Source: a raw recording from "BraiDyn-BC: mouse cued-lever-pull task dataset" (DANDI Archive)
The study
25 water-restricted, head-fixed mice learned over 15 sessions to pull a lever with the right forelimb within 1 s of a tone and hold it for water. The collection was made to relate cortex-wide activity to movement and to behavioural change during learning.

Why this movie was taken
It samples training day 5 (49 of 70 trials rewarded) in awake female VG1-GC#129 (VGluT1-Cre::Ai162, 160 days). GCaMP6s in excitatory neurons reports population calcium, not single cells, through intact skull. Olfactory bulbs top, visual cortex bottom, left hemisphere left. Left panel: blue-excited fluorescence, fixed contrast. Right: blue minus violet dF/F (brighter = more active), against each pixel's 25th percentile in this clip, -5.3% to +19.7%; some blood-flow signal remains on vessels. 199 frames, 0-59.4 s, about 0.3 s each (9 raw frames averaged), so faster events blur. Motion-corrected by the authors; no scale. Tones (0.2 s): successful pull 3.8, 19.4, 47.9 s; too-short pull 33.6, 42.9 s; missed 38.1 s. Water: 4.4, 20.1, 48.7 s. Many pulls and licks also occur outside trials; longer pulls 4.3-6.9, 11.4-12.9, 20.0-22.3, 48.6-51.1, 52.8-54.8, 56.2-58.0 s; longest licking 18.1-27.3 s.

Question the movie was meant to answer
Where and when does dorsal cortical activity change, if at all, around tones, pulls, licking and water, and do the hemispheres differ?

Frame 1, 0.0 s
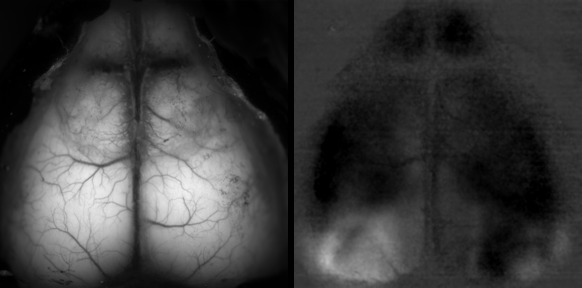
Excitatory neurons across the dorsal cortex of this awake mouse report their pooled spiking and synaptic drive through GCaMP6s, which brightens as calcium enters active cells. From front to back lie the olfactory bulbs, frontal and motor cortex, the somatosensory areas (lateral and central), retrosplenial cortex along the midline, and visual cortex. Callosal fibres link the hemispheres and often make their activity mirror-symmetric, while limb and visual pathways mostly cross. A right-forelimb pull should therefore engage left motor and forelimb somatosensory cortex most directly, although in other mice movement, licking and arousal recruit both hemispheres widely. The recording tests which of these patterns accompanies tones, pulls and water at this early stage of training.

Now, 3.8 s before the first tone, the cortex is strikingly uneven. Left visual cortex is active, strongest at its lateral edge, whereas its right counterpart is weakly active laterally and low more medially. Motor, somatosensory and bulb signals sit near or below their own clip baselines, lowest in lateral somatosensory cortex on both sides, so sensorimotor cortex is relatively quiet. The visual asymmetry may reflect input to the right eye or spontaneous activity; one frame cannot separate these. Vessel-shaped lines are residual blood absorption, not neuronal activity.

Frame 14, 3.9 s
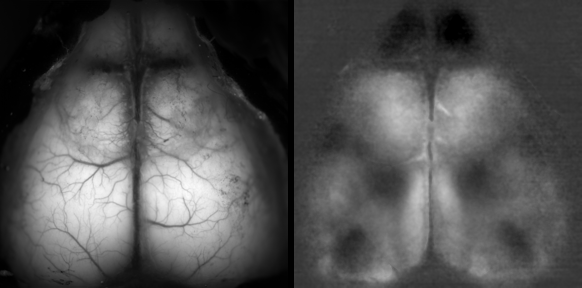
Before any tone, the cortex passes through a sequence of activity patterns that is largely bilateral but often stronger on the left. The left visual activity drops by 0.6 s as somatosensory and frontal cortex rise broadly. By 1.2 s activity is strongest in central somatosensory cortex on both sides, probably the limb and trunk territory, while visual cortex falls low. Brief lick contacts at 0.2-0.4 s and a short uncued pull at 0.5 s precede this peak, so touch and body feedback from them is a likely source. It fades by 1.8 s, leaving a small left focus, and the olfactory bulbs are briefly active at 1.2-1.8 s.

Retrosplenial cortex then rises from 2.1 s, more on the left, and medial frontal-motor cortex follows from about 2.4 s. Left visual cortex flares again, peaking at 3.3 s, while the right responds little. At 3.9 s frontal-motor activity is stronger and nearly symmetric. Its build-up began about 1.4 s before the 3.8 s tone, so the tone cannot have started it; arousal, anticipation or preparation for licking, which starts at 4.0 s, could have. The last increase overlaps tone onset, so a small tone response remains possible. Bright midline vessels at 0.6 and 3.9 s are blood or motion residue.

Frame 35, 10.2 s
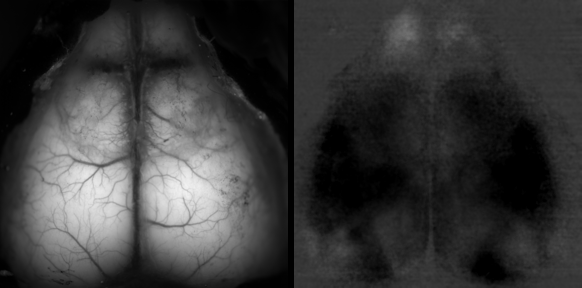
The rewarded pull is accompanied by a shift of activity from midline cortex to sensorimotor cortex on both sides. By 4.8 s, within the pull and just after water at 4.4 s, the retrosplenial bands have dimmed. Broad frontal and lateral activity is joined by foci in central somatosensory cortex, probably limb or trunk territory, with the right one stronger (about 16% against 12%). A simple left-dominant response to a right-forelimb pull is therefore not seen; bracing, whole-body movement and licking could recruit both sides. Tone, licking (from 4.0 s), pull and water fall too close together to separate.

The central foci weaken from then on, but on the right activity spreads to posterolateral somatosensory cortex by 5.7-6.0 s and outlasts the left at 7.2 s, just after release, while medial motor cortex falls low. Continuing touch or body feedback probably contributes, along with slow GCaMP6s decay. The bulbs are active too, perhaps through sniffing. By 8.1 s sensorimotor activity has collapsed, leaving weak retrosplenial and right posterior signals.

A short uncued pull with licking at 8.5-9.2 s is followed by a brief burst at 9.3 s: visual cortex jumps on both sides (about 16% left, 11% right), starting on the left at 9.0 s, and retrosplenial cortex rises with it, with a weak sensorimotor rise. At 10.2 s nearly all cortex is quiet, lateral somatosensory areas most. The bright midline at 4.8-6.0 and 9.0 s is vascular or motion residue.

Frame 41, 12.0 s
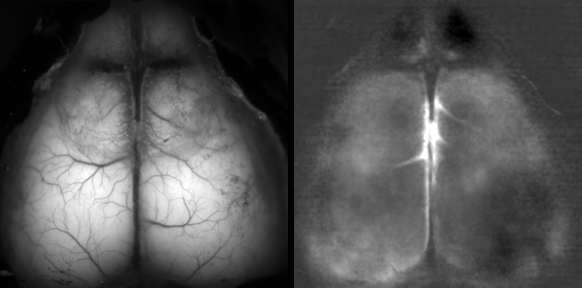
An uncued pull recruits much the same sequence as the rewarded one: midline cortex first, then sensorimotor cortex on both sides. Retrosplenial and medial motor cortex begin rising together by 10.5 s, while lateral somatosensory cortex is still very low, and form strong symmetric bands by 11.1 s, before the listed pull starts at 11.4 s. With no tone here, this build-up is internally generated or tied to unlisted small movements; preparation or rising arousal are plausible. It strengthens the earlier view that a tone is not required.

During the pull, frontal activity spreads and the retrosplenial bands fade by 12.0 s, when central somatosensory foci appear. The left one is broader and lies farther forward, plausibly right-forelimb territory, while the right is smaller. This fits crossed forelimb feedback better than the first pull did, but one pull cannot establish it. Left posterior cortex also exceeds right. The intense midline vessels brighten from pull onset, so movement or blood artefact contaminates adjacent cortex.

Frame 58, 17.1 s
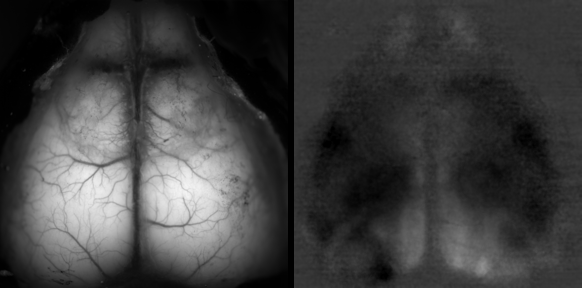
The uncued pull ends with sensorimotor cortex strongly engaged on both sides. By 12.9 s, around release, frontal and anterior somatosensory cortex are almost symmetric, while medial motor and retrosplenial cortex have fallen. The central somatosensory focus, probably limb or trunk territory, is stronger on the left (about 9% against 6%), and this bias lasts until about 13.8 s. It thus moves from the more anterior territory at 12.0 s to the central one, which keeps crossed forelimb feedback plausible without proving it. The pattern persists at 13.8 s because movement continues: a second short pull at 13.3-13.7 s and licking until 13.7 s follow the first. By 14.4 s the central territory has faded, but a lateral band remains, perhaps driven by face or mouth movement; the bulbs and left visual cortex are active too.

Retrosplenial and medial motor cortex climb from about 14.7 s and peak at 15.3 s, as another short pull with licking (15.3-15.7 s) begins without a tone. This midline state is thus not specific to sustained pulls, and its start slightly precedes the movement; the bright midline vessels may inflate the peak. A modest frontal and somatosensory rise on both sides follows at 15.9 s, repeating the midline-to-sensorimotor order, and decays to weak, diffuse activity at 16.2 s. By 17.1 s lateral somatosensory cortex is very low on both sides, leaving modest retrosplenial and right medial visual activity before the next tone.

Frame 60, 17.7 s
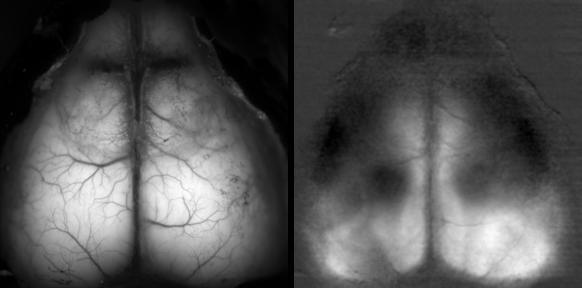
Visual cortex on both sides switches abruptly from low to strong activity, while sensorimotor cortex does not follow. At 17.4 s retrosplenial cortex and the medial part of right visual cortex are rising, but a patch farther lateral on the right and much of left visual cortex are still low. By 17.7 s the right patch has filled in and left visual cortex has risen too, most at its lateral edge. The right side stays stronger, the reverse of the earlier left-sided flares, so the asymmetry is not a fixed property of this mouse's hemispheres.

Medial motor cortex rises with the retrosplenial bands, whereas lateral somatosensory cortex and a left central somatosensory patch remain low and the bulbs dim. No tone or listed longer pull occurs here, so a spontaneous wave, an eye movement or an arousal change is plausible, possibly synchronised through callosal or shared thalamic input. Changing visual input cannot be excluded.

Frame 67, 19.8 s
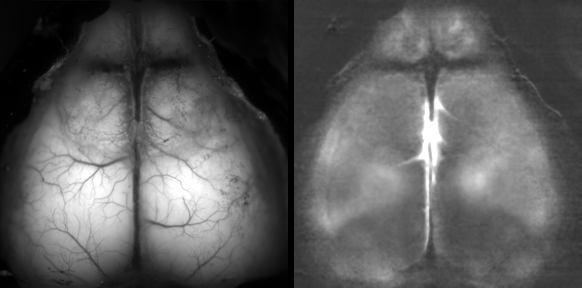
The cortex switches from its visual-midline state to a sensorimotor one as licking begins, more than a second before the tone. Visual, retrosplenial and medial motor activity peak at 18.0 s, then fall sharply by 18.3 s, straddling lick onset at 18.1 s, while lateral sensorimotor cortex recovers from its low. Movement-related blood or motion signal may exaggerate so fast a drop. Weak bilateral somatosensory foci appear by 18.6 s and spread laterally by 19.2 s, when the bulbs are also active, plausibly reflecting orofacial and body feedback with sniffing.

The 19.4 s tone therefore reaches an already engaged cortex. Central foci sharpen at 19.5 s, and frontal and somatosensory activity broadens by 19.8 s, with the right focus stronger, while visual cortex stays low. Tone response, pull initiation and continued licking could all contribute. The midline rise peaked well before this pull, so it may precede movement generally rather than prepare lever pulls. The intense midline vessels are contamination.

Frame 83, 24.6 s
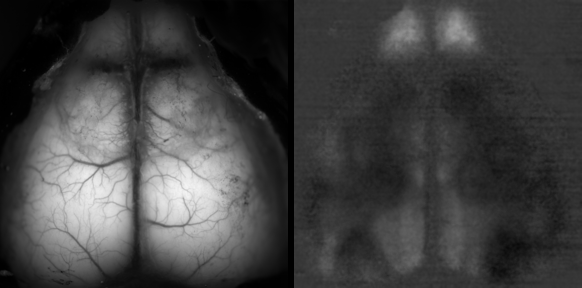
The second rewarded pull drives the strongest sensorimotor activity so far, and that activity wanes before licking ends. Central somatosensory cortex, probably limb or trunk territory, surges on both sides to a peak at 20.4 s, just after pull onset and water, with frontal and lateral cortex also active, and is still high at 20.7 s. The right focus is again stronger, most clearly during the rise at 20.1 s, as in the first rewarded pull, arguing further against simple left dominance; bracing or whole-body movement could explain it. Activity is already lower at 21.3 s while the lever is held, so movement onset or water arrival may matter more than holding.

Around release at 22.2 s somatosensory activity persists beside low medial motor and retrosplenial cortex, then fades by 23.1 s. Visual patches grow from then, larger on the left, and after another short pull at 23.3-23.8 s visual cortex on both sides flashes strongly at 24.0 s (about 14% left, 12% right), together with retrosplenial cortex. This repeats the brief visual burst that followed the short pull at 8.5-9.2 s. By 24.6 s visual and sensorimotor cortex are quiet and retrosplenial cortex weakly active, although licking continues to 27.3 s: licking alone does not sustain the broad response, though its rate may have changed. The bulbs outlast it, perhaps through sniffing or odour.

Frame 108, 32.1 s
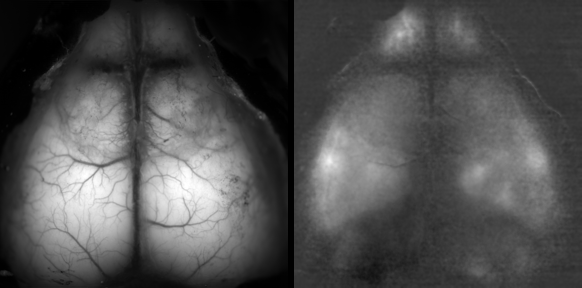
Between trials the cortex keeps cycling through bilateral states, and most sensorimotor rises follow short uncued pulls or licks rather than arising alone. Almost the whole dorsal cortex falls quiet at 24.9 s, visual cortex most. Visual and retrosplenial cortex rise at 26.4-26.7 s, and a short pull at 26.9-27.4 s is followed at 27.3-27.6 s by a somatosensory surge on both sides. It is stronger in left anterior territory (about 11% against 7%), plausibly right-forelimb cortex, which fits crossed feedback. The foci are already fading at 28.2 s, when right visual cortex is very low.

At 28.5-28.8 s visual cortex, mainly left, rises with retrosplenial and medial motor cortex without any listed event, so a spontaneous change or unlisted movement is possible. A very brief pull and licks at 29.7 s precede a modest somatosensory rise at 30.0-30.3 s. Visual activity then favours the right, peaking at 31.2 s, so its asymmetry is again transient.

By 32.1 s lateral somatosensory cortex has surged on both sides, more on the left, with central activity on each side and a weaker frontal rise. It follows brief licking at 31.5-31.7 s, so mouth, face or whisker input is a likely drive; neither reward nor a pull is needed. Retrosplenial cortex rises briefly at 31.2-31.5 s beforehand. The right bulb's dips at 26.4-27.0 and 29.4-29.7 s begin before the midline vessels brighten, so movement artefact alone does not explain them.

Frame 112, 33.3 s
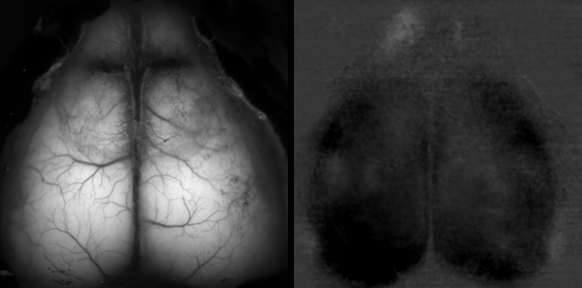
The sensorimotor surge collapses within about a second, leaving almost the whole dorsal cortex quiet just before the 33.6 s tone. Frontal activity falls first: by 32.7 s it is low, while somatosensory activity has shrunk to lateral foci on both sides, stronger on the left, with only weak central activity. These foci fade through 33.0 s and are barely present at 33.3 s. Their gradual loss fits a short burst of probably face or whisker input that stops, with slow GCaMP6s decay stretching the tail; slightly longer sensory feedback could also explain why they outlast frontal cortex.

A weak left visual patch appears at 32.4-32.7 s, then visual cortex drops very low, more on the left. Reduced excitatory drive is likely, but a delayed, incompletely corrected blood-volume rise could deepen so widespread a low. The bulbs again outlast cortex, the left longer. Unlike at 19.4 s, the coming tone should meet a largely disengaged cortex, with no midline build-up yet visible.

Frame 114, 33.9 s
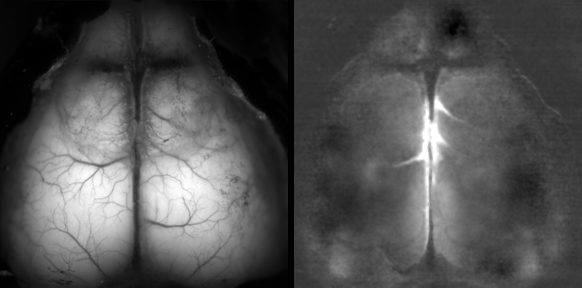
The quiet cortex switches on from the midline outward around the 33.6 s tone. In the frame at 33.6 s, retrosplenial and medial motor cortex rise together on both sides, while lateral somatosensory cortex stays very low. By 33.9 s frontal and lateral cortex have recovered broadly, and a faint left central somatosensory focus and paired lateral visual patches have appeared.

Because no midline build-up was visible at 33.3 s, this is the best candidate so far for a tone-evoked rise, through either auditory alerting or rapid arousal. However, similar midline states arose without tones at 10.5 and 15.3 s, each leading into a pull, and here the pull and licking start at 33.8 s, too close to the tone to separate. In a later session of this same mouse, ten missed tones without lever pulls evoked no detectable midline or somatosensory rise, so movement preparation is the likelier explanation.

Activity is nearly symmetric, without left motor dominance. The intense midline vessels at 33.9 s, coinciding with the pull and licks, suggest movement or blood artefact, which may inflate the adjacent cortical signal; the cleaner bands at 33.6 s are more convincingly neuronal. The right bulb's dip is already present at 33.6 s, before the vessels brighten, so it is not simply the same artefact.

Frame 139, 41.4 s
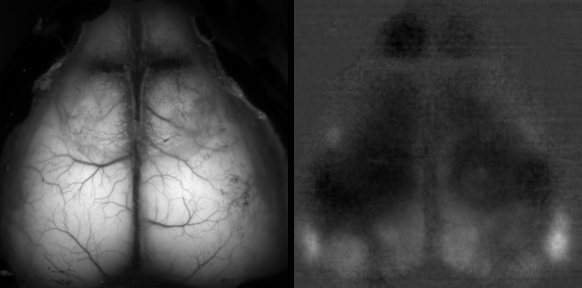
After the too-short pull, the cortex repeats its midline-to-somatosensory sequence without reward. Central somatosensory foci, probably limb or trunk territory, peak on both sides at 34.5 s after brief pulls at 33.8 and 34.3 s, and are still active at 35.1 s with the bulbs, while visual cortex is low, especially on the left. By 36.3 s weaker central and lateral activity remains.

Visual, retrosplenial and medial motor cortex are then strongly active together at 37.8 s, just before the missed tone at 38.1 s, and are already falling as it sounds, so this tone reaches a cortex with low lateral sensorimotor activity. The mouse does not pull but licks at 38.4-38.7 s, and a modest bilateral sensorimotor rise accompanies this at 38.7-39.0 s. Licking is therefore a likelier source than the tone itself, and neither the midline state nor the switch guarantees a timely pull. The midline state returns at 40.2 s, with visual activity favouring the left, without a tone, pull or lick; it therefore weakens a tone-specific reading of 33.6 s and shows that the state can occur without recorded movement. Central somatosensory cortex is very low then.

By 41.4 s sensorimotor cortex is broadly quiet, leaving far-lateral posterior foci, stronger on the right, perhaps auditory or temporal association cortex; no listed tone accompanies them.

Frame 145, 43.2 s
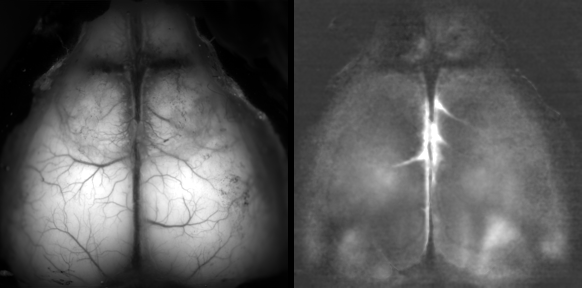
Sensorimotor cortex re-engages around a too-short pull without the midline build-up seen earlier, so that state is not an obligatory first step. The deep sensorimotor low lifts from 41.7 s, and paired anterolateral foci, perhaps face or mouth territory, appear briefly at 42.0 s. Right visual cortex then rises while a left central somatosensory focus emerges by 42.6 s, before the 42.9 s tone; uncued limb movement or lever contact could explain the latter.

By 43.2 s, frontal and lateral cortex have brightened broadly and central somatosensory foci occupy both sides, the left stronger. This suits crossed right-forelimb feedback, but the left focus predates the tone, and the intense midline vessels signal contamination that may inflate the sudden widespread rise and the bulbs' recovery. Retrosplenial cortex stays modest through 42.9 s. The far-lateral posterior foci persist without a tone and weaken by 43.2 s, making tone-evoked auditory activity an unlikely explanation for them.

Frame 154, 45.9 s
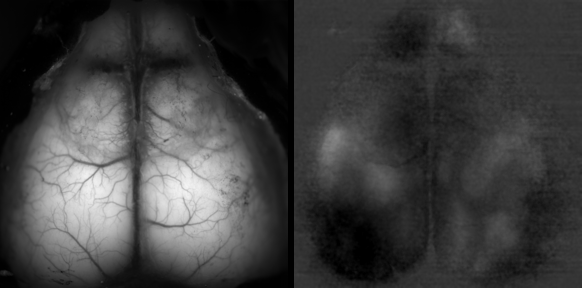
The unrewarded, too-short pull at 43.1 s and a second brief pull at 43.6-44.0 s, both with licking, are followed by a strong sensorimotor surge on both sides, so neither water nor a sustained pull is needed for it. Central and lateral somatosensory cortex and frontal cortex are strongly active by 43.8 s, while medial motor and retrosplenial cortex are far weaker and fall low by 44.7 s. The surge remains strong at 44.4 s, after the midline vessels have faded, so it is largely neuronal rather than contamination.

The left central focus is the stronger one (about 16% against 11% at 43.8 s) and persists through 45.6 s, a larger and longer left bias than around 12.9 s. This fits crossed right-forelimb feedback, although both rewarded pulls favoured the right, so posture or other movements probably contribute.

Frontal activity again fades first, by 45.0-45.6 s, leaving somatosensory foci; by 45.9 s the left lateral one, perhaps face or whisker territory, is most prominent. Visual patches on both sides disappear by 45.6 s; left visual cortex then falls very low as the right weakly recovers. The bulbs peak around 44.4 s, perhaps with sniffing, and the right outlasts the left.

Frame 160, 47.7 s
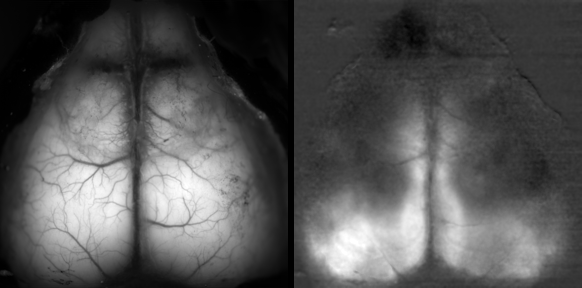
The cortex moves from the fading somatosensory surge into its midline state, and visual cortex then joins on both sides, all starting well before the 47.9 s tone. Retrosplenial cortex rises in near symmetry by 46.2 s as the left lateral somatosensory focus fades, and medial motor cortex follows by 46.5 s. Right visual cortex is briefly active at 46.2-46.5 s while the left stays very low, so the left retrosplenial rise does not need strong activity in left visual cortex; callosal or shared thalamic input is plausible.

The midline bands strengthen from 47.1 s, and visual cortex surges by 47.4 s, becoming stronger on the left at 47.7 s. This reversal within about a second suggests shifting visual input, eye movement or a spontaneous wave. Lateral sensorimotor cortex stays low, much as before the missed tone, so this state does not by itself predict trial outcome. The bright midline vessels are absent, making a largely neuronal rise more convincing, although faint skull-edge lines at 47.4-47.7 s hint at slight movement.

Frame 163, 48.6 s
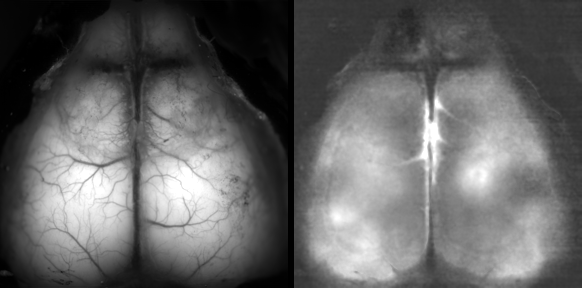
Around the rewarded tone, the cortex switches from its midline state to a sensorimotor one, and the right hemisphere leads. By 48.0 s, just after the 47.9 s tone and as licking begins, retrosplenial and medial motor activity have started to fall, right visual activity has dropped by more than half, and a focus has appeared in right central somatosensory cortex. That focus strengthens through 48.6 s (about 17% against 13% on the left) as frontal and lateral cortex rise on both sides; the matching left territory rises only diffusely.

Because the focus appears before the listed pull at 48.6 s and water at 48.7 s, neither can have started it. Licking, which starts at 48.0 s, postural bracing, left-limb movement or early unlisted lever contact is plausible, and a tone contribution remains possible. All three rewarded pulls now show a stronger right focus, opposite to the expected crossed right-forelimb bias, so left-body bracing may recur with successful pulls.

Left visual cortex stays strongly active throughout, brightest near its anterolateral border by 48.6 s, while the right first drops and then recovers. The midline vessels brighten again from 48.0 s, so movement or blood artefact may exaggerate the broad rise, but less readily the localised right focus.

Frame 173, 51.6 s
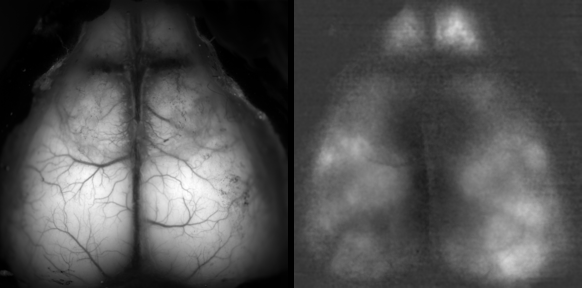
The rewarded pull produces a right-dominant response that lasts through much of the hold, then a more balanced sensorimotor state. Right central somatosensory cortex peaks by 49.2-49.5 s (about 19%), just after pull onset and water, while the left responds more broadly and visual activity falls away. The right focus then declines steadily but still exceeds the left at 50.1 s, and the sides come close only by 50.7 s, about two seconds into the pull. Its excess is therefore strongest around the start of the pull but not confined to it, which fits bracing that relaxes gradually.

The balance shifts laterally on both sides through 50.7-51.0 s as the central foci and frontal cortex fade, perhaps from face, mouth or whisker input. A smaller left anterolateral focus persists, plausibly right-forelimb or orofacial territory. The pattern outlasts the midline vessel brightening, so it is largely neuronal.

By 51.6 s, after release at 51.1 s, sensorimotor activity wanes and midline cortex is very low, while visual and posterolateral cortex rise, more on the right. The bulbs, active since 49.2 s, remain strong, perhaps through sniffing.

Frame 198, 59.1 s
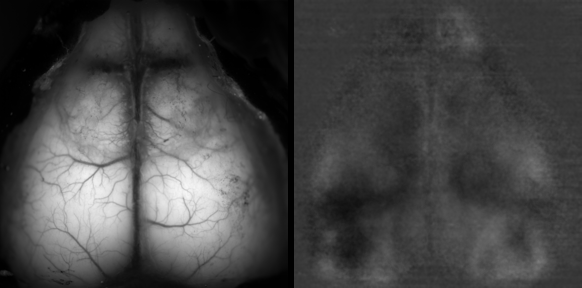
Two uncued pulls, both with licking, each recruit sensorimotor cortex on both sides without tone or water, and the cortex then falls quiet. Before each pull visual cortex brightens with the midline bands: at 52.5 s, just ahead of the 52.8 s pull, much more on the right (about 15% against 10%), and at 56.1 s, at the start of the 56.2 s pull, more on the left (about 13% against 9%). Each precedes strong vessel brightening, so a state change just before movement is plausible.

During the first pull broad frontal and somatosensory activity follows by 54.0 s. Somatosensory cortex is stronger on the left from 53.1 s, and the left central focus still dominates at 55.2 s, just after release, consistent with crossed right-forelimb feedback. The midline vessels have faded by then, supporting a neuronal origin.

Early in the second pull, at 56.7 s, frontal cortex is modestly active beside a low in right lateral somatosensory cortex; the intense vessels make nearby signal unreliable. The right central focus leads only slightly at 56.7-57.3 s, and by 57.9 s the sensorimotor surge is strong and nearly symmetric, while left visual cortex is low. The right-sided excess of rewarded pulls is thus reversed in the first pull and weak in the second.

By 59.1 s, about a second after release, most activity has collapsed although licking continues, leaving weak right visual and lateral somatosensory signals.

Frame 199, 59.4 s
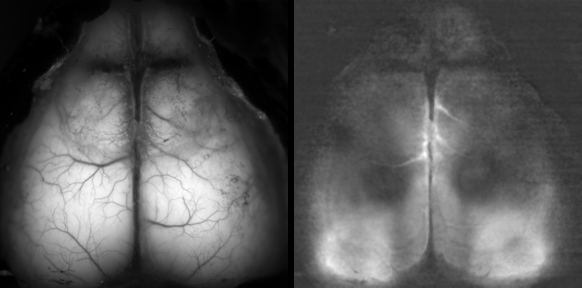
Visual cortex on both sides switches from low to strongly active within about one frame, as the mouse makes a very brief uncued pull at 59.3 s during licking that has continued since 56.2 s, with no tone or water. The left makes the larger jump because it was lower at 59.1 s, yet both sides end nearly equal at about 12%, brightest toward the posterolateral edge. Retrosplenial and medial motor cortex rise symmetrically with them, while central somatosensory cortex stays low.

This repeats the visual-midline state of 17.7, 37.8 and 47.4 s, so a tone is not required. Like 17.7 and 52.5 s it falls close to movement onset, so preparation, an abrupt arousal change or an eye movement accompanying movement could drive it; changed visual input or a spontaneous wave remain possible. Callosal or shared thalamic input could synchronise the hemispheres. The intense midline vessels have reappeared with the pull, so movement or blood artefact probably inflates the adjacent medial motor signal, but hardly explains the sharply bounded visual patches. The recording ends before showing whether a sensorimotor phase follows.

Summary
Excitatory neurons across the dorsal cortex alternate between two largely bilateral states, probably coordinated by callosal and shared thalamic input. In one, retrosplenial and medial motor cortex are active, often with visual cortex, while lateral somatosensory cortex is usually low (2.7-3.3, 10.8-11.1, 17.4-18.0, 37.8, 40.2, 46.2-47.7, 52.5, 59.4 s). In the other, central and lateral somatosensory and frontal cortex are active, plausibly from movement commands and body feedback, and midline cortex falls low as it continues (4.8-7.2, 12.9-13.8, 19.8-22.2, 43.8-45.6, 48.6-51.0, 57.9 s).

The two states are ordered around movement. Averaged over 13 lever or lick bouts, retrosplenial and visual activity is already raised about 0.3 s before onset, when somatosensory cortex is at its lowest; somatosensory cortex peaks 0.6-0.9 s after onset and the olfactory bulbs about 1.2-1.5 s after. Exceptions exist: sensorimotor activity rose without a midline build-up at 42-43 s, and midline states at 28.5, 40.2 and 46.2 s had no listed movement at onset. Small movements suffice: somatosensory cortex surged at 32.1 s after only brief licking, then nearly all cortex fell quiet by 33.3 s. Frontal activity commonly fades before lateral somatosensory activity. Midline vessels brighten almost only around pulls and licks, so residual motion or blood signal limits interpretation there at movement onset.

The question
Partly answered. Sensorimotor cortex rises on both sides around cued and uncued pulls and short licks, usually within about a second. Water is unnecessary (12.9, 43.8, 57.9 s), and activity fades by 24.6 s although licking continues. No tone-specific response is established: the rise at 33.6 s is the best candidate, but a pull and licks follow within 0.2 s, similar rises occur without tones (10.5, 15.3, 40.2 s), the missed tone at 38.1 s was followed by licking, and ten missed tones in another session of this mouse evoked no detectable rise.

The hemispheres differ transiently. Central somatosensory activity favours the right around all three rewarded pulls (4.8, 20.1-20.7, 48.3-50.4 s) and the left around several unrewarded ones (12.9, 43.8-45.6, 53.1-55.2 s). Visual cortex is the least symmetric area (left-right correlation 0.68, against 0.97 in retrosplenial and 0.94 in central somatosensory cortex), matching other mice, in which activity is most bilateral near the midline and less so in monocular visual cortex (PMC6510533). One mouse, few trials and 0.3 s averaging cannot separate causes or show learning.

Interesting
1. The right central somatosensory excess around rewarded pulls opposes the expected crossed right-forelimb bias. At 48.0-48.3 s it appears before the listed pull and water, though with licking, so left-body bracing is plausible. It is not consistent in the more anterior, probably forelimb, territory, and a rewarded pull by this mouse on day 8 showed the opposite bias. Confidence is low with three trials; align all sessions to left-limb video or electromyography, and map limb areas by touch.

2. Visual cortex switches on within about 0.3-0.6 s and changes its favoured side: left at 0.0 s, right at 17.7 s, left at 47.7 s, right at 52.5 s, nearly balanced at 24.0 and 59.4 s. The pattern is clear, but its cause is uncertain: eye movement, arousal or a spontaneous wave. Track both pupils and gaze, and repeat in darkness.

3. The midline-visual state tends to come just before movement of any kind: licking (18.0 s), rewarded and unrewarded pulls (47.7, 52.5, 56.1 s), and a missed trial in which the mouse licked instead (37.8 s). It may mark preparation or arousal rather than readiness for the cued pull. The early retrosplenial rise recurred in this mouse on day 8, but in two other mice it peaked at or just after onset, so confidence that it leads movement is moderate. Elsewhere, self-initiated lever pulls and body movements could be decoded from cortex seconds ahead (PMC9671502). Relate pre-movement state to pupil size and full body video, then silence retrosplenial cortex before movement.

